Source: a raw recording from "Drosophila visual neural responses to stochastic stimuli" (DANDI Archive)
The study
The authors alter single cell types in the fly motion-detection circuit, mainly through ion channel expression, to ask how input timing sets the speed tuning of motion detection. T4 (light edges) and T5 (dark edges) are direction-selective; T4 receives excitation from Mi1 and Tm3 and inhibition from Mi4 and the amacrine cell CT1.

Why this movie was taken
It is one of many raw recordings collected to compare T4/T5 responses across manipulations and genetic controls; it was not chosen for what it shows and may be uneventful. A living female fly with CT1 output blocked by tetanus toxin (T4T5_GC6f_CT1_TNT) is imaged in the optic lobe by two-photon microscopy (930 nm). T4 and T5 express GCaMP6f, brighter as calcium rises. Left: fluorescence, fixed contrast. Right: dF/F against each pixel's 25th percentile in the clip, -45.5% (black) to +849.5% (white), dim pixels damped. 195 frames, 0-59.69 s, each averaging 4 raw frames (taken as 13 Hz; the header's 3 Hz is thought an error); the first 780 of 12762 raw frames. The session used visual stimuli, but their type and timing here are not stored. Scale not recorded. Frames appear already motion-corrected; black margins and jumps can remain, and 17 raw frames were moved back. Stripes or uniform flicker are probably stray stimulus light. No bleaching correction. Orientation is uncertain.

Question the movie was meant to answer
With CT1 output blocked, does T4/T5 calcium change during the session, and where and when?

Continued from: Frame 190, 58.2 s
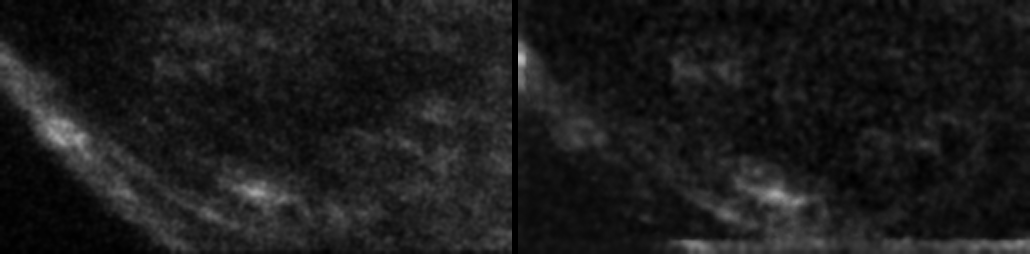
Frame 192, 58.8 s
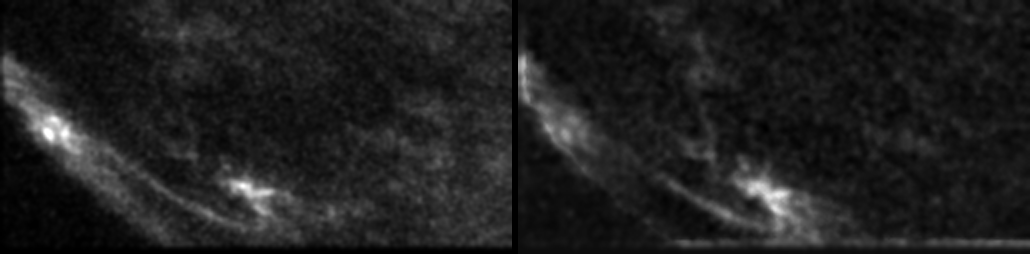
T4 and T5 calcium keeps building beside the smooth band, so this third response is still in its rising phase. The clump gains most by 58.5 s, when a side branch lights up toward the tissue margin. By 58.8 s its dF/F has spread through both branches with a diffuse halo beyond, much as the first response's clump forked and then merged. That repeat strengthens the case for the same columns being driven again.

The band segment resolves into two bright spots at 58.5 s that hold at 58.8 s with a moderate dF/F rise, and the strand becomes a continuous line. Their abrupt sharpening as the brain shifts suggests a focus change added to real calcium entry. In the deep neuropil the weak patch fades, while a faint, thin process appears by 58.8 s, leading toward the clump; it may be an active neurite or one newly in focus.

Without CT1 output, the strong drive still leaves most surrounding tissue quiet.

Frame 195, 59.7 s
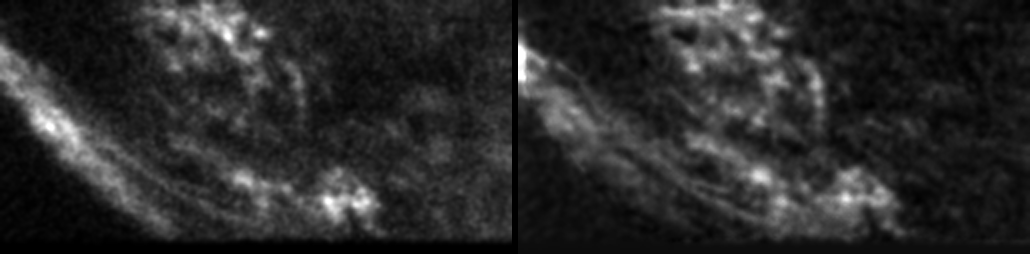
T4 and T5 recruit a much larger population, and the third response now follows the first in sequence as well as place. In the deep neuropil a broad patch rises weakly at 59.1 s and strongly by 59.4 s, and an arc on its far side joins it. Beside the band, the clump peaks near 59.1 s and then eases, while a branching cluster farther along reaches high fluorescence and dF/F by 59.7 s. The band segment gains until about 59.4 s, then softens as signal extends along it.

This wider recruitment follows onset by about two seconds, as it did near 10.8 s, so a repeated stimulus, perhaps an edge sweeping across retinotopic columns, fits well. The sudden fine texture at 59.7 s is partly a focus shift, and the glare at the band's end is probably displacement.

The clip ends mid-response. With CT1 output blocked, T4/T5 calcium clearly changes, in localised, recurring episodes separated by rest; whether those responses are abnormal needs controls.

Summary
T4 and T5 neurons compute the direction of moving light and dark edges from differently timed inputs. Here CT1, a column-by-column inhibitory partner, cannot release transmitter, and GCaMP6f reports the resulting T4/T5 calcium. A small clump flashed at 0.3–0.9 s, then the cells rested until about 8 s. A clump, a strand and a segment of the smooth band then activated, and by 10.8 s recruitment had spread outward to the deep neuropil and a branching cluster farther along the layer beside the band. Calcium fell from 11.1 s and was near rest by about 13.5 s. A second response began at 32.6 s with a weak loop; from 34.2 s its main wave ran the opposite way, from the far side toward the band, and it ended by 38.2 s. A third began near 57 s, repeated the first's sites and outward sequence, and was still under way at 59.7 s. Smaller responses came at 24.9–26.8 s and 48–51.7 s. Stray light beyond the tissue rose during the strong responses, stayed high while the cells rested (13–20 and 38–44 s), and fell before and during the small ones. The active sites were probably retinotopic columns crossed by edges.

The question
Yes: T4/T5 calcium changes with CT1 output blocked, and the movie clearly answers whether, where and when within this clip. Strong episodes occupy the deep neuropil, the layer beside the band and one segment of the band. Rest at 0.0 s against 10.8 s shows the first; 35.1 s, the second; 38.2 s, recovery; 59.7 s, the third. Gains in raw fluorescence support real calcium entry, whereas the rims along the band at 35.1–35.7 and 44.6 s are displacement. Control flies recorded on the same light schedule also respond during the same brightening phases, so the timing comes from the stimulus, not from losing CT1. Single flies imaged in different planes and contrasts cannot show whether CT1 loss alters response size, duration or direction selectivity.

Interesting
First, the second response swept the same columns in reverse: far side to band, where the first and third ran band to far side. A bright edge alternating in direction would do this, and each sweep would favour different T4 subtypes. I am confident of the reversal, although movement changed focus during the second; the cause is inferred. Stimulus logs and subtype-specific GCaMP would test it.

Second, the cells were silent under steady light, strong while it rose and weak while it fell. Since T4 detects light edges and T5 dark ones (PMC7069908), the strong responses are probably mainly T4 and the weak ones T5. Alternatively, the dark edge's best columns lay outside this plane. Confidence is moderate for the timing, low for the cell types. Imaging T4 and T5 separately would decide.

Third, the small responses near 25.5 and 50.5 s lit the same forked neurites, about 25 s apart, and the second also lit the clump that flashed at 0.3 s. This favours stimulus drive over spontaneous activity. Imaging in darkness, and CT1-intact controls in the same plane, would show whether such responses to dimming are normal or reflect weakened inhibition.

